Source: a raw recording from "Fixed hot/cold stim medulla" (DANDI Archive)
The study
The authors image live larval zebrafish while the water flowing past them is warmed and cooled, and ask how neurons of the medulla represent hot and cold. Optical planes were recorded one after another, each during its own run of the same sequence of about 18 min.

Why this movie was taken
It is one plane (index 2) of fish 91 (6 days post fertilisation, nac -/-; Elavl3-H2B:GCaMP6s), one recording of many and not chosen for what it shows. The plane was aimed at the medulla, but the field can include neighbouring regions; no structures are labelled. H2B:GCaMP6s sits in neuronal nuclei: each small spot is a nucleus, brighter when its neuron is active. One grey panel, 171 frames of 6.3 s (15 raw frames averaged), 0-1068 s, 0.893 µm per pixel. Approximate temperatures: near 24.7 °C to 33 s; cooled to 19.8 by 80 s; warmed in steps to 24.2 (108 s), 28.8 (166 s), 32.0 (224 s); cooled from 311 s, reaching 18.4 by 499 s; warmed to 24.2 (549 s), 30.7 (669 s); cooled from 738 s, 19.3 by 927 s; warmed 972-1012 s to 26.8; 25.3 at 1053 s; 27.6 at 1068 s. Averaging hides fast events; motion and bleaching are uncorrected, and the focal plane may drift. Contrast is fixed; orientation may be rotated or mirrored.

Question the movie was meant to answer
Does the fluorescence of nuclei in this plane change with water temperature, and if so, where and when?

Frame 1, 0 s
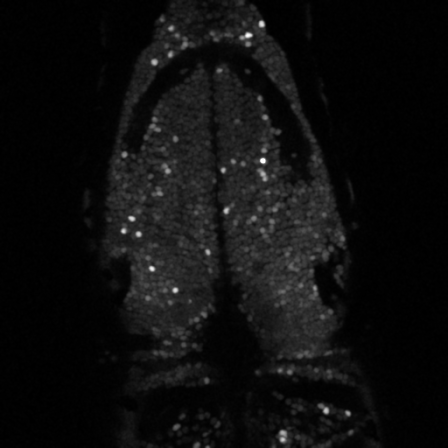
The hindbrain of a 6-day larval zebrafish fills most of this plane. Thousands of closely packed neurons form two halves on either side of a dark midline cleft, and each spot is one neuron's nucleus carrying H2B:GCaMP6s. The tapering end probably leads toward the spinal cord and the widening cleft is probably the fourth ventricle, with the oblique bands beyond it perhaps cerebellar, though nothing is labelled. The dark crescent enclosing the tapered part is probably neuropil and axon tracts, which contain few nuclei.

In larval zebrafish generally, trigeminal and other somatosensory neurons detect skin temperature and pass it to hindbrain circuits, where some cells follow warming, some cooling, and some the rate of change. That activity helps steer swimming. Here the water will be cooled and warmed repeatedly, to test which neurons follow temperature and whether they repeat.

For now the water is steady near 24.7 °C, and most neurons are dim. A scattered minority are bright, notably along the lateral edges of the packed nuclei, beside the midline and near the tapered end. They may be tonically active or rich in indicator, and one frame cannot separate these. Their brightness is therefore baseline, not yet a thermal response. Nuclear calcium follows firing slowly, so sustained changes should show best.

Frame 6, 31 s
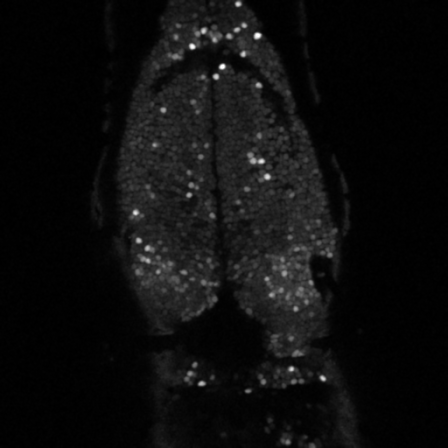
Most of the change here comes from a different layer of hindbrain entering focus, not from neurons changing activity. The neuropil crescent thins and retreats on both sides, packed nuclei fill its place, and the ventricular cleft widens while the oblique bands shrink to a narrow strip. Anatomy cannot remodel this way in 31 s, so the plane has shifted, probably dorsally, fastest in the first 6-13 s and more slowly afterward. The clusters of bright nuclei flanking the ventricle on both sides emerge during this shift, so they may be newly sampled cells.

Between 25 and 31 s the layout is nearly stable, yet several nuclei beside the midline brighten together, mostly in one half, while their neighbours hold position. That is better evidence of real firing. The water is near 24.7 °C as this frame begins, but the average runs to about 37 s and cooling starts at about 33 s. The rise could therefore be the first response to cooling, or a spontaneous or swim-related one.

The bright cells at 0 s cannot serve as the baseline I suggested, since many have left the plane.

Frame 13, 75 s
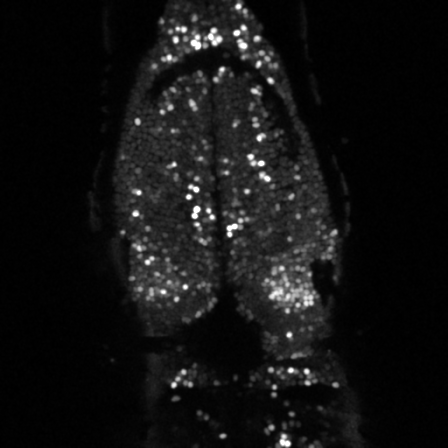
As the water cools from about 24.7 to just above 20 °C, a widening subset of hindbrain neurons becomes active. Paramedian cells and the cluster lateral to the ventricle in one half rise together from 31-50 s, then more paramedian cells join on both sides of the midline. The stronger cluster intensifies steadily, its counterpart less so until 75 s, perhaps because the plane is tilted. Neurons in the tapered end, beyond the neuropil crescent, brighten mainly from 63 s. Most neighbouring nuclei stay dim and the anatomy is largely stable, so neither drift nor a general temperature effect on GCaMP explains the main rise.

The cells probably receive cold-driven sensory input, although slow nuclear calcium can itself turn sustained firing into a ramp. At 75 s many scattered neurons appear together, but some nuclei look doubled, so movement, perhaps a swim, may contribute. The paramedian rise that began in the 31 s frame has continued throughout, which fits a response to cooling from its outset. Rewarming will test whether these cells follow cold.

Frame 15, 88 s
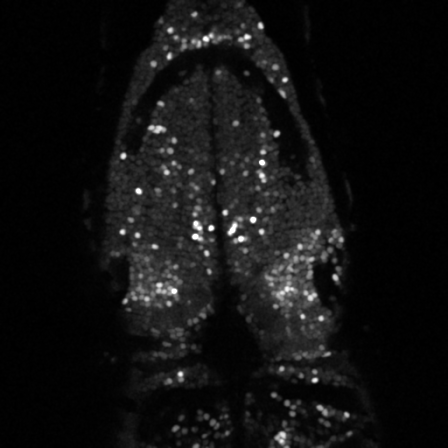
The hindbrain has shifted relative to the focal plane again, so most of this change is a different set of neurons being sampled. The neuropil crescent thickens and extends along both flanks, the ventricular cleft narrows and more nuclei appear in the bands beyond it. This partly reverses the early shift and is mostly done by 82 s. The doubled nuclei at 75 s were probably its onset, perhaps a swim or body movement, so the many neurons that lit up then are weaker evidence for cold activity than I suggested.

Bright paramedian neurons remain on both sides of the midline near the temperature minimum (19.8 °C at about 80 s), though many may be different cells. The two lateral clusters become more alike as a matching dark gap opens beside the weaker one, supporting plane tilt as the cause of their asymmetry. From 82 to 88 s the stronger cluster and the tapered end dim as rewarming begins, but continuing drift could explain this too.

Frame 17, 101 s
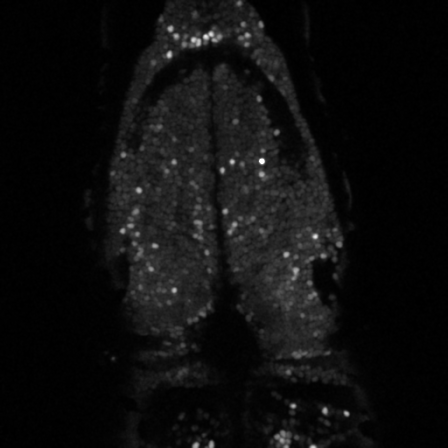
As rewarming continues toward 24 °C, many neurons active in the cold fall quiet. The paramedian cells on both sides of the midline and the two clusters lateral to the ventricle dim together. Nuclei that were bright at 82 s keep roughly a third (clusters) to a half (paramedian) of their brightness at 94 s and about a quarter in both groups by 101 s. Many paramedian nuclei can be followed in place as they fade, and from 88 to 94 s there is little anatomical change. This makes loss of cold drive more likely than drift for the dimming I left open at 88 s. The neuropil crescent does change slightly by 101 s, so some losses near it may be focal.

The dimming is selective. One nucleus near the crescent stays very bright, while a few beside the midline, a group along one lateral edge and some in the tapered end brighten. These may be early warming-responsive cells, or spontaneously active or newly in focus. Since the indicator decays slowly, firing probably fell before the fluorescence did. The next cooling must show whether the cold pattern repeats.

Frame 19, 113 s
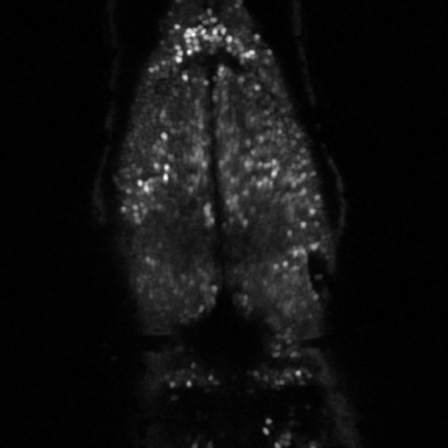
Another layer of hindbrain enters the plane while many neurons there are active. By 107 s the neuropil crescent is already receding along the flanks and the ventricular cleft widening. The abrupt step comes by 113 s: the crescent shrinks to a remnant at the tapered end, and paramedian nuclei blur into streaks along the body axis, as if they moved during averaging. The direction matches the early shift, so it is probably dorsal again. A neighbouring plane of this fish, recorded in its own run, also shifts dorsally at this stage of rewarming, so thermal movement of the mount probably drives the slow part. The streaks could add a swim or struggle.

Dense groups of bright nuclei now fill the tapered end and the lateral hindbrain on both sides, while a band just on the ventricular side of them stays dim. This bilateral pattern could reflect motor-related firing, early drive from warming (just above 24 °C), or simply brighter cells entering focus; one blurred frame cannot decide. Few candidate warming cells from 101 s can still be followed, so they remain untested. Only the tapered end brightens progressively from 101 s, and it too is confounded by the shift.

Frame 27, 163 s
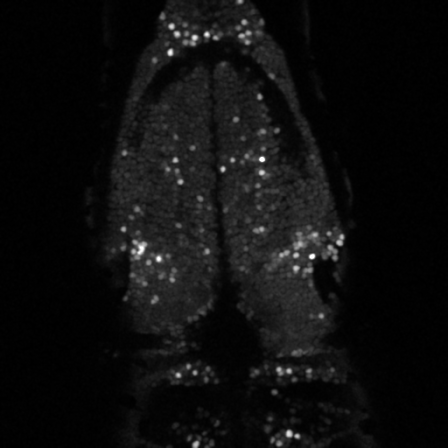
The neurons that lit up around the movement at 113 s fall quiet while the water holds near 24.3 °C. Warming had stopped by about 108 s, so the fade fits a swim- or struggle-related burst but does not exclude a brief response to warming itself. By 119 s the paramedian streaks have resolved into dim nuclei. The lateral groups then fade mostly by 132 s and a little more by 138 s, as expected if slow nuclear calcium is clearing. A small further shift by 132 s probably removed some cells too.

From 144 s, as warming resumes, the focal plane returns, probably ventrally and fastest between 157 and 163 s: the neuropil crescent extends again, the ventricular cleft narrows and the bands beyond it reappear. Nuclei smear again at 151 s, so the tissue also moved abruptly. Lateral groups beside the dark gaps shine on both sides at 157-163 s, near 28 °C. In the better-defined half they lie about 25 µm closer to the tapered end than the clusters that were bright in the cold, so warm- and cold-active cells here are probably different neurons, though refocusing could also reveal them. A few neurons beside the midline in one half brighten from 138 to 157 s, possibly with warming, while most paramedian cells stay dim.

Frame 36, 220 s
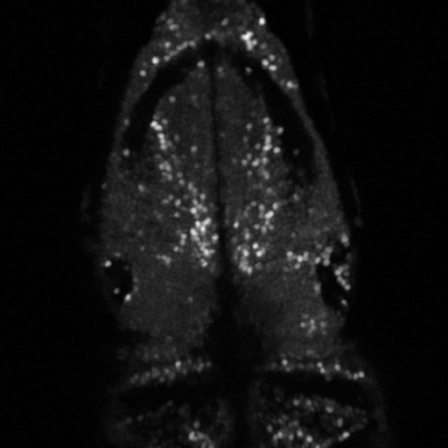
Paramedian neurons form bright oblique columns on both sides as the water nears 32 °C, but much of this comes from the hindbrain shifting in depth. The columns appear at 176 s, fade sharply by 182 s and are nearly gone by 188 s; losing so many cells that fast suggests a brief movement, though a short burst of firing is possible. They return at 214 s and strengthen at 220 s as the neuropil crescent thickens, the ventricular cleft narrows and lateral gaps open, so the plane has probably moved ventrally.

These columns are not the cold-active paramedian groups. The layer at 214 s closely matches that at 88 s, yet the bright cells form a long oblique line rather than the compact groups seen beside the midline in the cold. By 220 s the plane lies deeper than in that first cooling, so much of the later column is tissue not tested in the cold.

Candidates for warm or tonic activity are a few nuclei near the crescent in one half and many in the tapered end, which stay bright through 182-201 s. The lateral groups weaken between 188 and 201 s while the water holds near 29 °C, which could be adaptation, though slight dorsal drift may contribute.

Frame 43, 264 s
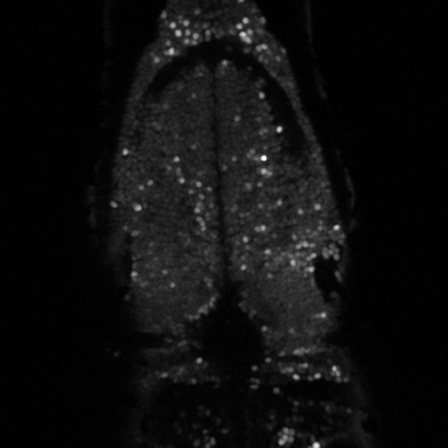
Lateral groups beside the dark gaps light up on both sides as the water reaches its warm plateau near 32 °C, rising sharply by 226 s and staying bright at 232 s. They sit closer to the tapered end than the clusters that were active in the cold, as at 163 s, so they are probably a separate population. They fade partly by 239 s, mostly in the half where they are weaker. The neuropil crescent and lateral gaps barely change from 226 to 239 s, so this rise and early fall probably reflect real firing. Because the fall comes without cooling, these neurons may signal the warming itself or adapt to heat, though a swim-related burst is possible.

The paramedian columns stay bright through 239 s, then fade by 258 s, more in one half. Part of this is probably the plane moving dorsally again: the ventricular cleft widens from 251 s, and by 264 s the crescent has thinned and one lateral gap has nearly closed. The denser bright nuclei in the tapered end at 264 s may therefore be newly sampled. One nucleus near the crescent stays in place and remains very bright from 251 to 264 s, so its activity is more convincing.

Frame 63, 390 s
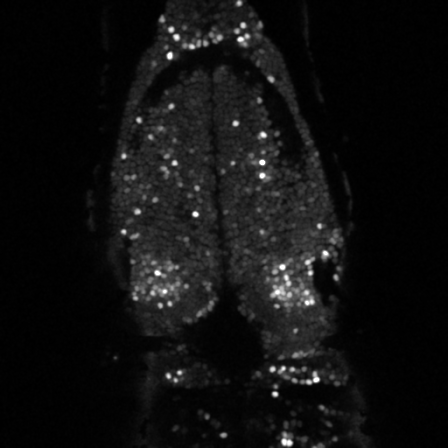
Bilateral populations lateral to the ventricle become active as the water cools from 32 °C, the clearest cold-associated change so far. The stronger cluster emerges by 346 s, near 28 °C, its counterpart by 358-364 s, and both are brightest at 390 s. Refocusing contributes: the plane shifts, probably dorsally, by 327 s as the neuropil crescent shrinks, then gradually returns. Yet at 390 s the crescent and lateral gap look much as they did at 264 s, when this tissue was dim, so drift alone is an unlikely cause. Because the clusters start while the water is still warm, they may sense falling temperature, although they are strongest near 23 °C.

A group beside the dark gap in one half flared at 283 s, after nuclei smeared at 270 s, and faded by 308 s, before cooling. It lies closer to the tapered end than the cold cluster and is probably warm-, movement- or spontaneously driven. Paramedian neurons on both sides shine at 327 s but are largely dim by 333 s with the anatomy still, so they probably fired a brief burst early in cooling, perhaps around a movement.

The very bright nucleus near the crescent at 264 s appears to be back, still bright, at 390 s; tonic activity or high indicator now fits it better than warmth.

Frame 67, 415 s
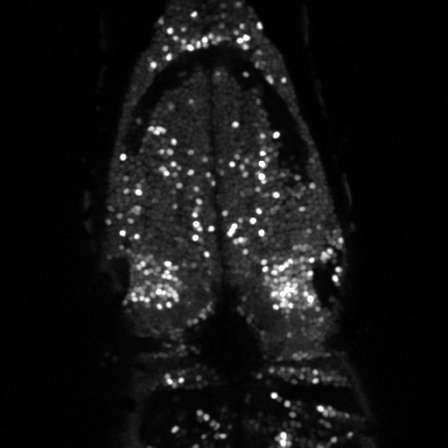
Continued cooling, from about 23 to 20 °C, is accompanied by recruitment of paramedian neurons on both sides of the midline, joining lateral clusters that were already active. One cell beside the midline appears faintly at 396 s, is strong by 402 s and is joined by adjacent cells by 408-415 s. In the other half, several neurons brighten around one that was already bright at 390 s. The first of these cells rise while nearby dim nuclei and the neuropil crescent barely change, which favours real firing. The clusters also strengthen.

Refocusing probably adds to the later gains, including those in the tapered end: by 408-415 s the crescent has deepened, a lateral gap has opened and the bands beyond the ventricle have changed, consistent with slow ventral drift.

Paramedian activity during a second cooling supports a cold-related population. Cells joining one by one could reflect different temperature thresholds or slow integration. However, paramedian cells and clusters rose together in the first cooling, whereas the paramedian cells follow here, so the order is not fixed.

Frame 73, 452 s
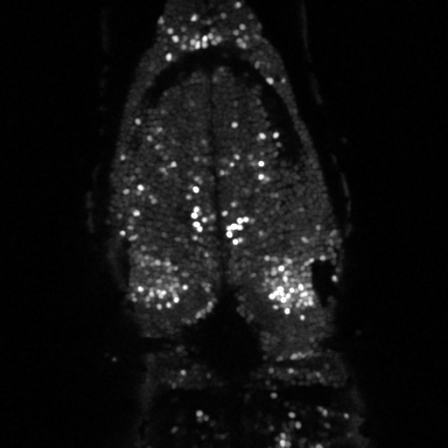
Paramedian neurons on both sides of the midline stay strongly active although fast cooling has ended (near 417 s) and the water now only drifts from 19.7 to about 19 °C. Sustained firing at a nearly steady low temperature suggests that these cells report cold itself. Between 415 and 427 s the anatomy is nearly still, yet a small pair beside the midline in one half brightens steadily next to cells already active, so recruitment probably continues one cell at a time.

The clusters lateral to the ventricle behave differently. Both peak by 421-427 s and then decline, by about a fifth in the stronger and by more than half in the weaker at 452 s. That is what neurons sensitive to falling temperature, or adapting to cold, would do.

Drift contributes from 433 s, and most clearly by 440-446 s, when the plane moves, probably dorsally: the neuropil crescent narrows, nuclei fill its trailing end and the bands beyond the ventricle dim. Many scattered bright neurons fade as this happens, so their loss is mostly a change of layer. Some paramedian cells vanish while adjacent ones appear, but the groups remain bright, which suggests that the active population spans several layers in depth. Plane tilt could explain part of the weaker cluster's larger loss.

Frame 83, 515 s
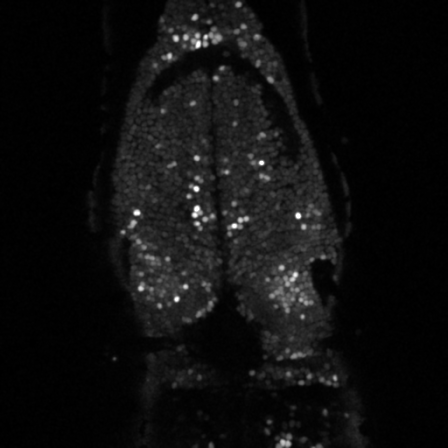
Paramedian neurons hold their activity through the cold, then quieten together as the water rewarms. Between 471 and 484 s a small plane shift probably swaps some of them for others, but the columns stay bright on both sides through 503 s, just past the 18.4 °C minimum. They begin to dim at 509 s, and by 515 s the same nuclei have lost about half their brightness in place, with the anatomy nearly unchanged. Together with the first rewarming, this is good evidence for a cold-active population.

The clusters lateral to the ventricle weaken earlier but only partly, by about a quarter between 477 and 503 s while the water stays near 18.5 °C. That suggests adaptation or sensitivity to falling temperature, though residual drift could contribute. Their remaining activity then falls with rewarming alongside the paramedian cells, so the clusters carry some cold signal too.

A few lateral neurons, inconspicuous at 503 s, shine in one half by 515 s. They may respond to warming, as lateral-edge cells seemed to at 101 s, or to a swim.

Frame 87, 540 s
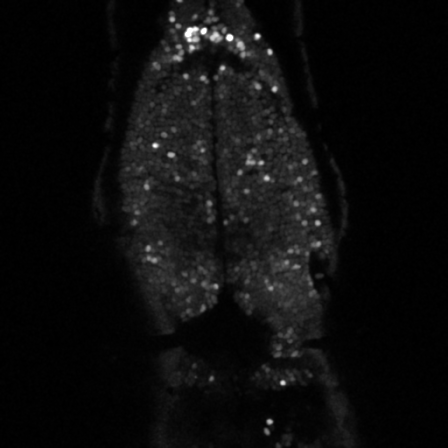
The paramedian neurons finish switching off as the water rewarms toward the low 20s. By 521 s the same nuclei on both sides of the midline have dimmed in place, with the neuropil crescent unchanged, and by 528 s almost all are dim. Loss of cold drive followed by slow calcium clearance explains this well, although a slight shift by 528 s may remove a few. The clusters lateral to the ventricle fade over the same frames and, if anything, lag: their nuclei keep about a third of their cold brightness at 528 s. The decline is selective: a nucleus in one half stays bright, as do cells at the opposite lateral edge. Part of one cluster brightens at 528 s while its counterpart fades, so the clusters do not act as one unit.

At 534 s nuclei smear along the body axis and the crescent collapses, then a new layer resolves by 540 s, so its lateral bright cells cannot be called warming-responsive. A similar jolt came at 113 s, also roughly half a minute into rewarming from cold, but nuclei also smeared at 151 and 270 s without such a rewarming. Warmth may provoke swims or struggles, or the mount may shift thermally. The tapered end is brighter, but its layer changed too.

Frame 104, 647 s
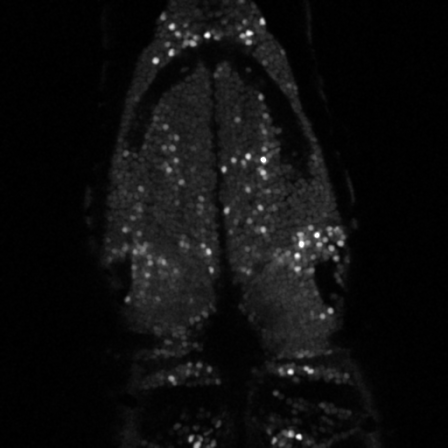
Many neurons on both sides of the hindbrain fire a brief synchronous burst at 572 s, while the water holds near 24.3 °C. Nuclei across the tapered-side half and along both lateral edges brighten at once in sharp, nearly still tissue and most are dim again by 578 s, leaving a dim band on the ventricular side. Two lateral neurons in one half outlast it, fading by 591 s. With no temperature step to trigger it, the burst is probably swim- or arousal-related. Its layout resembles that at 113 s, which strengthens the motor reading of that event. A similar flash recurs at 635 s, with slight smearing, just as warming begins.

The layer at 609 s is nearly that of 540 s, and many lateral neurons bright then are now dim, although the water is only 1-2 °C warmer and steady. Their activity probably belonged to the jolt at 534-540 s, though a transient response to warming would also have faded. One nucleus in the other half stays bright through 628 s, suggesting tonic activity or high indicator. The tapered end also stays bright, without a clear rise.

By 647 s the plane has shifted strongly, probably ventrally: the neuropil crescent widens and the bands beyond the ventricle appear. A group beside one dark gap shines much more than its counterpart near 27 °C. That recalls the warm activity at 157-163 s, but refocusing could have revealed it.

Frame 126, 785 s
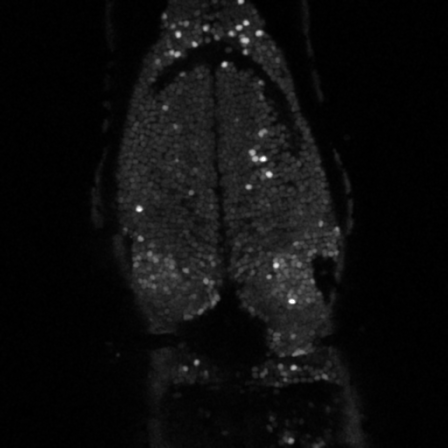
Populations lateral to the ventricle begin to brighten in both halves as the water starts cooling. Between 760 and 785 s many nuclei there brighten modestly together, more in one half, while the neuropil crescent and ventricular cleft hold still. The clusters emerged similarly early in the previous cooling, and the water is still near 28 °C, so they probably sense falling temperature rather than absolute cold. Slight drift or swim-related drive remains possible.

The warm plateau before this sampled a deeper layer, reached through a shift at 641-666 s with smeared nuclei at 653-660 s. By 666 s paramedian columns shine on both sides near 30 °C, and many of the same cells stay bright from 691 to 716 s. Similar columns appeared near 32 °C, at 220-258 s. They are tonic or driven by heat, but their layer is deeper than any seen in the cold and their cells are not those of the compact cold-active groups, so they say nothing against cold tuning in that population.

Nuclei smear along the body axis at 729 s, at the end of the warm plateau, and by 741 s the plane has moved, probably dorsally. The columns' disappearance is therefore not evidence of silencing. A few cells near the crescent stay bright through 785 s, probably tonically.

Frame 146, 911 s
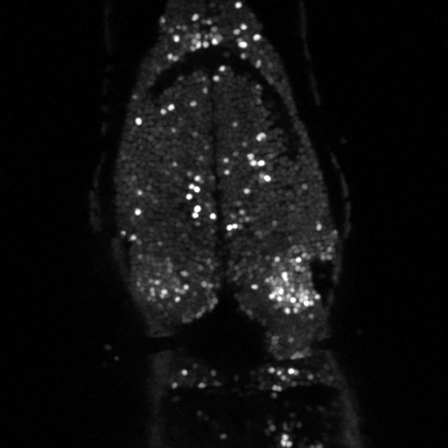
The third cooling recruits the clusters lateral to the ventricle first, then paramedian neurons. The clusters follow its two steps. By 798-804 s more of their cells are active on both sides as the water falls toward 26 °C. They then sag, the stronger one to about a quarter of that level by 848 s, while the water only drifts from 25.8 to 24.5 °C (816-870 s). When fast cooling resumes near 870 s the stronger cluster climbs again and is more than ten times its 848 s level by 911 s, near 21 °C. The layers at 804, 867 and 911 s are much alike, so drift alone cannot explain this. Falling temperature is probably a major drive, while the larger second rise leaves room for absolute cold or slow integration. The weaker cluster follows less closely.

From 879 to 892 s, near 23 °C, several paramedian cells in one half switch on while their neighbours stay dim; by 911 s more join and a pair lights up across the midline. Real firing explains this better than drift, and the sequence of clusters then paramedian cells repeats the second cooling's. There the paramedian cells joined at about 22-23 °C, so a threshold in this range is plausible. The same bright nuclei near the neuropil crescent persist at both ends of this interval, probably tonically.

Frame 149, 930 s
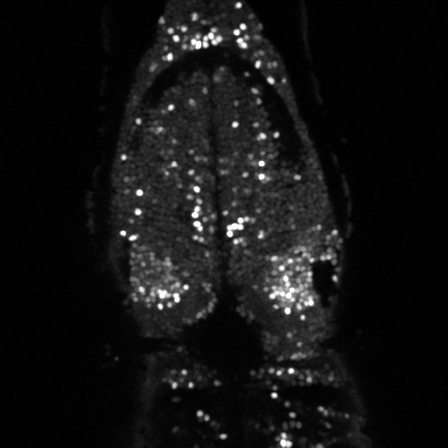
Paramedian neurons on both sides of the midline are still being recruited as the third cooling approaches 19.3 °C. The pair that lit up by 911 s is joined by adjacent cells at 917 s, while nearby nuclei and the neuropil crescent barely change, so the first additions are probably real firing. The group then grows to a compact cluster by 930 s.

The later gains are mixed with drift. From 924 s, and most clearly at 930 s, the crescent deepens and the bands beyond the ventricle gain nuclei, probably a ventral shift. In the opposite column, cells toward the tapered end and one beside the midline fade while others appear on the ventricular side, more like a change of sampled cells than silencing.

The weaker lateral cluster brightens, narrowing the difference with its counterpart, which stays active. Cold drive may contribute, but a dark gap opening beside it by 930 s suggests that tilt and refocusing do too. Neither population shuts off here, but the water was falling until about 927 s, so this interval cannot separate sensitivity to cold from sensitivity to cooling.

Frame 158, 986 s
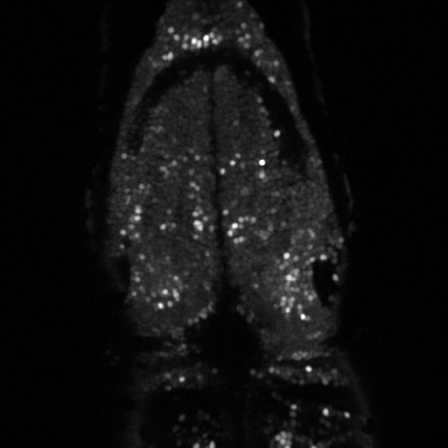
Paramedian neurons hold their cold-driven activity while the water stays near 19 °C, then quieten on both sides as rewarming begins (slowly from 972 s, quickly from 982 s). The same compact groups flanking the midline stay bright through 967 s, soften by 980 s and have lost about half their brightness by 986 s, with many nuclei still identifiable in place. A nearby nucleus stays very bright, so the loss is selective. The neuropil crescent thickens between 967 and 986 s, however, so a focal shift, probably ventral, accounts for some loss, including perhaps that in the tapered end.

The clusters lateral to the ventricle begin to fade earlier, from 930-942 s, once cooling has stopped, while the water is still cold and the anatomy barely moves. Nuclei tracked from 942 s keep only about two thirds or less of their brightness at 974 s, against about nine tenths in the paramedian cells. Adaptation or sensitivity to falling temperature probably explains this partial loss. The rest falls together with the paramedian cells as the water warms, as in the second rewarming, so the clusters are not silenced first.

Several cells toward one lateral edge appear by 980-986 s. Similar cells showed at 101 and 515 s, hinting at early warming responses, but refocusing could reveal them.

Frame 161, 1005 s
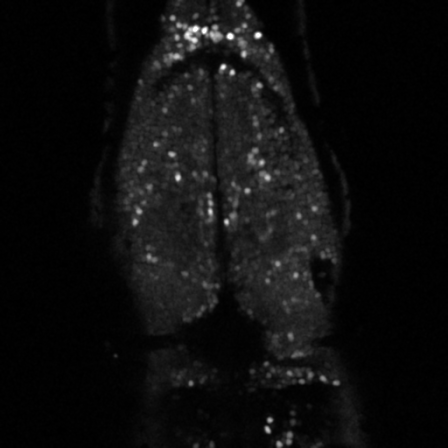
The paramedian neurons largely switch off before the hindbrain is jolted. From 986 to 993 s the same nuclei on both sides of the midline fade in place, as do both lateral clusters, while a very bright neighbour and the neuropil crescent barely change. This is the third shut-off on rewarming, and residual drift cannot easily explain it.

Meanwhile, cells at one lateral edge and beside the dark gap in the other half brighten at 993 s in nearly stable tissue. That strengthens the case for early warming responses that I only hinted at for 986 s, although arousal before a movement could also drive them.

At 999 s nuclei smear along the body axis, and by 1005 s another layer, probably dorsal, resolves with a thinner crescent. Jolts have now followed all three rewarmings from cold, near 22-25 °C, but similar smears came at 151, 270, 653 and 729 s in warm water, and almost none during the long coolings or in the cold. Warmth or warming may make the fish struggle or shift the mount, rather than rewarming from cold in particular. The tapered end brightens again, perhaps with motor activity, but it and the new midline rows are confounded by the shift.

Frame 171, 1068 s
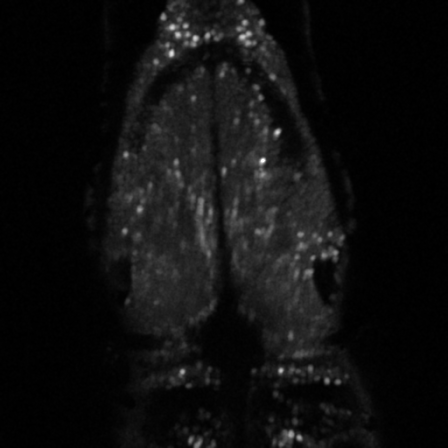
Populations flanking the ventricle brighten in both halves as the water slips from about 27 to 25.3 °C, most clearly between 1037 and 1049 s, and stay active at 1055 s. The rise is modest beside that in the large coolings, but the layers at 1037 and 1049 s match closely, so drift is an unlikely cause. Activation during mild cooling, far from the cold extreme, supports sensitivity to falling temperature, though one small dip cannot prove it.

A curved row of neurons beside the dark gap blazes at 1018 s, fades from 1024 s and is quiet by 1037 s, before lighting up in part again at 1062 s as warming resumes and the plane shifts ventrally. It may have fired around the jolt, but lateral groups in this place also shone during earlier warming (157-163 and 641-647 s), so a response to warming near 26-28 °C is just as plausible. The tapered end stays bright through 1055 s, so tonic activity or high indicator fits it better than the motor burst I suggested at 1005 s.

By 1068 s nuclei smear and the neuropil crescent thickens: another jolt, now probably ventral, during renewed warming and again without starting from deep cold. The new layer's activity cannot be read.

